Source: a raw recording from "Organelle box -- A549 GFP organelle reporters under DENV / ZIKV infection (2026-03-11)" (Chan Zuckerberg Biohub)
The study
Live A549 human lung adenocarcinoma cells, each well carrying one GFP-tagged organelle marker, were imaged in 3D every 6 hours on a spinning-disk confocal, either uninfected (two wells) or infected with Dengue or Zika virus. The collection allows organelles to be compared across these conditions.

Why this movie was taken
It is one uninfected control field (well B6) among 17 control, 9 Dengue and 9 Zika fields with this marker. Left, in grey: GFP-tagged GOLGA2, a Golgi apparatus marker, as a maximum projection that may not span the cells' whole depth. Right: label-free phase of the same field, one plane, reconstructed from brightfield. There are only 4 frames, at 0, 6, 12 and 18 h after the first; 0.353 µm per pixel. Filming began a few hours after virus was added to the infected wells; no virus dose is given. Fluorescence is reduced in size and shown at gamma 0.7 with fixed contrast, so the brightest parts can saturate. Bleaching, drift and focus are uncorrected. Cells can move, divide or detach unseen between frames, and fields of one well may overlap. Nobody chose this field for what it shows.

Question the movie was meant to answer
In uninfected cells, how do the GOLGA2 signal and the cells' number, shape and arrangement compare between time points, as a reference for infected wells?

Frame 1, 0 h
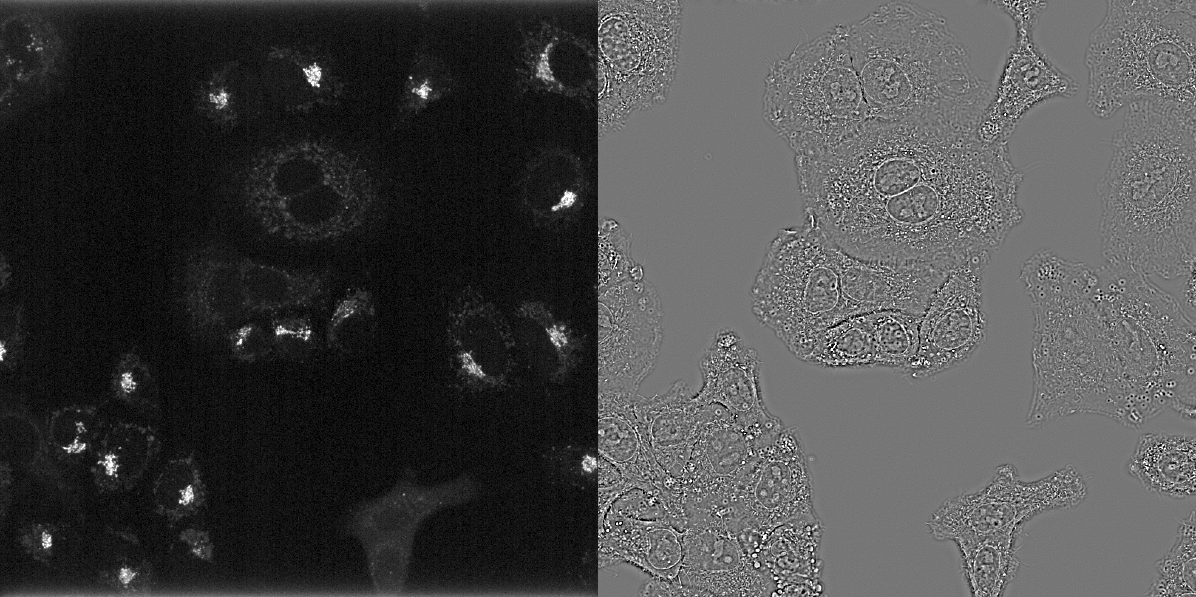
These A549 cells each build a Golgi apparatus that receives newly made proteins and lipids from the ER, modifies their sugars and sorts them onward. GOLGA2 (GM130) is a matrix protein of its cis face, the entry side, where it helps tether incoming vesicles; in RPE-1 cells its loss mildly fragments the ribbon, so it also helps hold stacks together [PMC6464164]. In interphase mammalian cells, dynein gathers those stacks along microtubules near the centrosome; at mitosis the ribbon disperses and later reassembles. Dengue and Zika particles mature through this pathway, so this uninfected field gives the baseline for judging Golgi changes in infected wells.

At the start, most cells hold GOLGA2 in one compact, lobed cluster beside the nucleus, as expected of an intact ribbon. One small cell in the central island has two clumps joined by a thin bridge, a reminder that ribbon shape varies without virus. The large binucleate cell, probably a product of failed cytokinesis or fusion, shows only faint granular signal around both nuclei, and so does the cell below it, where two nuclei also touch. That could be dispersed Golgi, but low tag expression with autofluorescence is equally plausible. Two adjoining cells, isolated at the bottom of the field and each with its own nucleus, glow diffusely with no clear ribbon. Phase shows spread cells in islands with open substrate between them, leaving room to migrate and divide.

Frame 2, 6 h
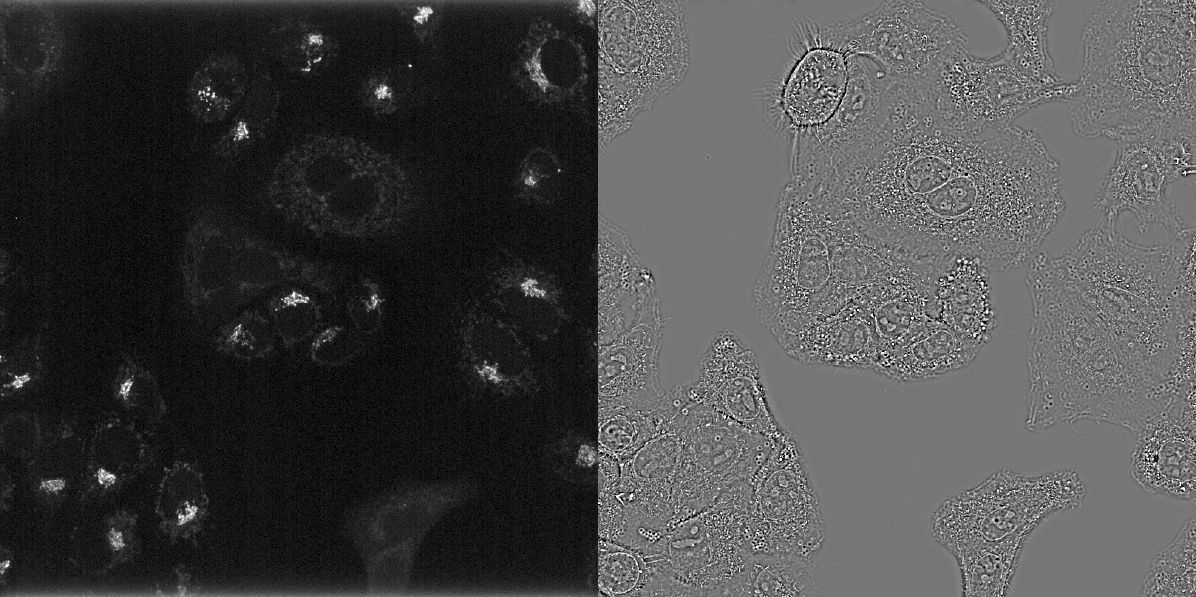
One cell at the upper edge of the central island appears to have entered mitosis. It has rounded up, leaving radial retraction fibres anchored to the substrate, its nuclear outline is gone, and its GOLGA2 is now scattered spots rather than one clump. In other mammalian cells, CDK1 phosphorylates GM130 at mitotic entry and importin-α then blocks its binding to the tether p115, helping the ribbon break up for sharing between daughters [PMC6754406]. That probably explains this pattern, though early detachment or death could also round a cell.

Along the island's lower edge, three GOLGA2-bright cells have become four. The left cell and the two-clump cell keep their places, each with one Golgi, while two cells with smaller nuclei stand where the largest of the three was, so that one probably divided; migration could also add a cell. The three-pointed cell at the island's upper right has spread against it, its Golgi still compact.

The binucleate cell keeps its faint granular signal, arguing against brief mitotic dispersal. The two diffuse cells at the bottom stay side by side, still without a ribbon. Most other cells retain juxtanuclear ribbons, so dispersed GOLGA2 in an infected cell need not mean infection.

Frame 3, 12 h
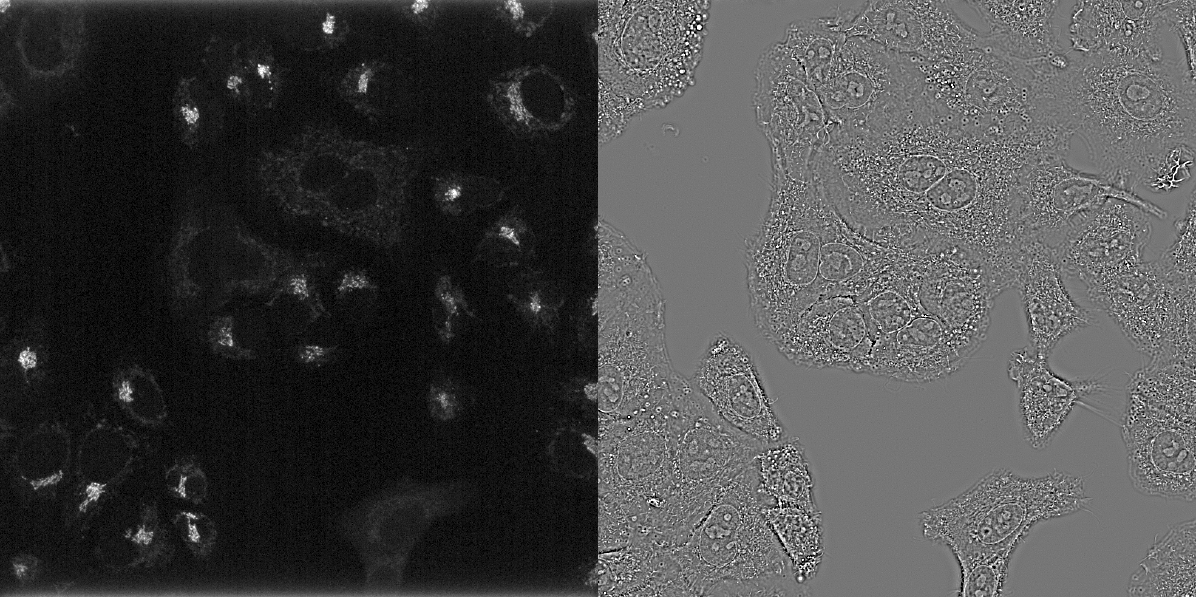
The cell that had rounded up at the island's upper edge has probably finished mitosis. Its rounded body is gone, and where it and a neighbour gave one scattered and one compact GOLGA2 pattern, three flat cells now carry three compact clusters. This strengthens the mitotic reading over death. In other mammalian cells, GM130 is dephosphorylated as mitosis ends and each daughter rebuilds its ribbon.

Another bright cell, at the edge of the lower-left island, appears to have divided unseen: two smaller adjoining cells now occupy its place, each with its own Golgi.

The cells right of the central island have multiplied as well as rearranged. Three GOLGA2 clusters have become five, and the clusters of the two broad cells, about 50 µm² each at 6 h, have given way to ones of about 20 to 30 µm². Where broad sheets lay, narrower cells with thin processes bridge toward the binucleate cell. The two lowest, joined end to end, stand where one broad cell was and may be its daughters; immigration could also contribute. The upper of these two has an elongated, looser Golgi, perhaps stretched with the cell or rejoining after division.

The lower-edge cells keep four clusters and lie flatter. The binucleate cell remains faint and granular, now for 12 h.

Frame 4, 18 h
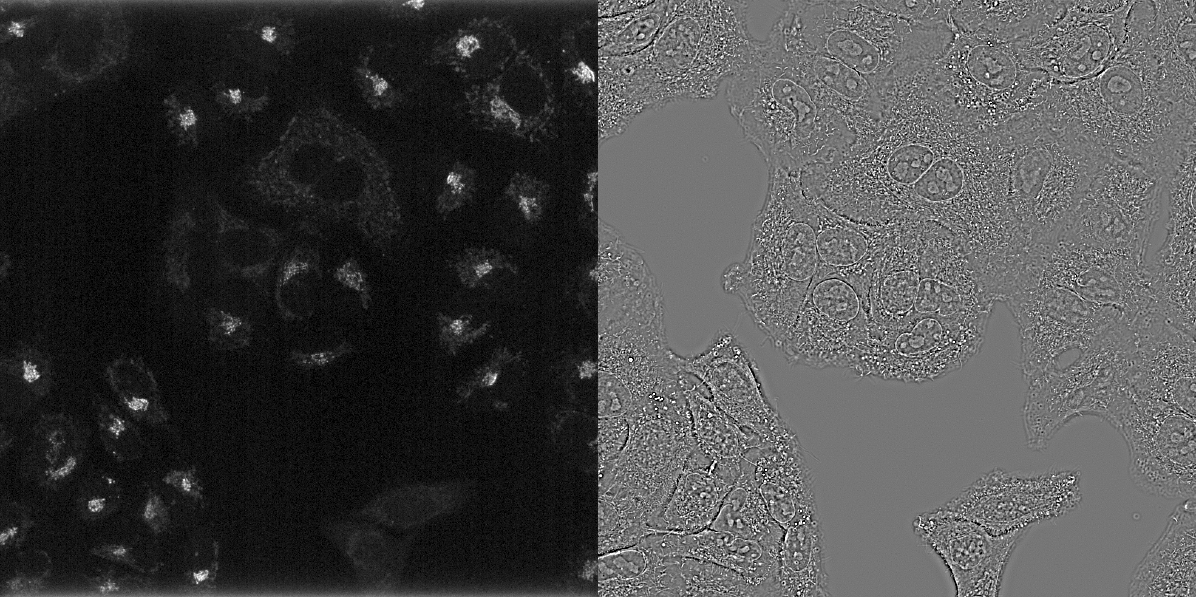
The uninfected cells keep growing and spreading while most retain a juxtanuclear Golgi. Division or immigration, or both, has crowded the lower-left island: GOLGA2 clusters there rise from about seven to about eleven, many of them smaller, with narrower cells and sharper borders in phase.

To the right of the central island, the bridging cells have flattened into a broad sheet, nearly closing the gaps between them. The same five clusters are present, so spreading and migration explain this better than division. None of those Golgi is as drawn out as the elongated one at 12 h, fitting temporary stretching or ribbon reassembly, although individual cells cannot be matched with certainty.

Below, the two diffusely glowing cells have shifted so that the lower one now lies beside the upper, with a clear dark border between them. Both nuclei were present from the start, so this is rearrangement rather than division, and neither cell has gained a ribbon.

The four lower-edge cells still vary: one Golgi arcs around its nucleus, another lies stretched thin. The binucleate cell stays faint and granular at 18 h. Infected wells should therefore be judged against this spread of shapes and rising crowding, not against a single compact form.

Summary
The Golgi receives ER cargo at its cis face, where GOLGA2 helps tether vesicles and link stacks into a ribbon. In these uninfected A549 cells, most ribbons remain compact and beside the nucleus while the population grows and rearranges.

At 0 h the cells sit in separate islands. By 6 h one cell has rounded up on retraction fibres with scattered GOLGA2, and a lower-edge cell of the central island has probably divided. By 12 h flat cells with compact clusters occupy the rounded cell's place, so it probably completed mitosis and rebuilt its Golgi. A cell in the lower-left island also seems to have divided by 12 h. Right of the central island, three clusters become five by 12 h as narrow bridging cells replace broad ones, and these spread into a nearly continuous sheet by 18 h while the lower-left island becomes more crowded. The binucleate cell stays faint and granular throughout. Active Golgi remodelling therefore seems to accompany division and migration without virus, although six-hour gaps hide the steps.

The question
The movie answers this partly. All four frames show mostly juxtanuclear GOLGA2, with a stable minority of extended, faint or diffuse patterns. Clusters in view rise from roughly 20 at 0 h to roughly 30 at 18 h, but division and immigration cannot be separated, and clusters undercount cells with faint or no ribbons. Clusters also become smaller, as expected if daughters share a Golgi, though bleaching or focus could contribute. Cells cover about 66% of the field at 0 h and 79% at 18 h, gaining steadily at each step as islands come into contact, although open substrate remains. Three other uninfected fields, two of them from the other well, also gain clusters and coverage, but their clusters do not all shrink. Scattered GOLGA2 in the rounded cell at 6 h shows why mitotic cells must be excluded. This movie has no infected comparison, and uncorrected bleaching and focus make brightness trends unreliable.

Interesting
1. The binucleate cell and the large cell below it share faint granular signal for 18 h. Two touching nuclei lie in the lower one too, with no border visible between them, so it is perhaps a second binucleate cell. Multinucleate cells might disperse their Golgi, or merely express little tag. Persistence is clear, cause is not. Staining endogenous GM130 and a trans-Golgi marker would distinguish these.

2. The two isolated bottom cells glow diffusely without a ribbon throughout. Each already has its nucleus at 0 h and a border shows by 6 h, so they did not arise by division during filming. Similar diffuse cells appear in another field of this well. Cleaved GFP, mislocalised tag or autofluorescence could explain the glow; I cannot choose. Spectral imaging, untagged controls and GM130 staining would help.

3. A large cell at the upper right keeps an extended Golgi hugging its nucleus, with weaker signal around the rest of the nucleus already at 0 h, as far as the field edge allows. The shape is fairly certain, assuming it is the same cell; it may reflect cell size, ploidy or centrosome position. Three-dimensional imaging with DNA and centrosome markers could test this.

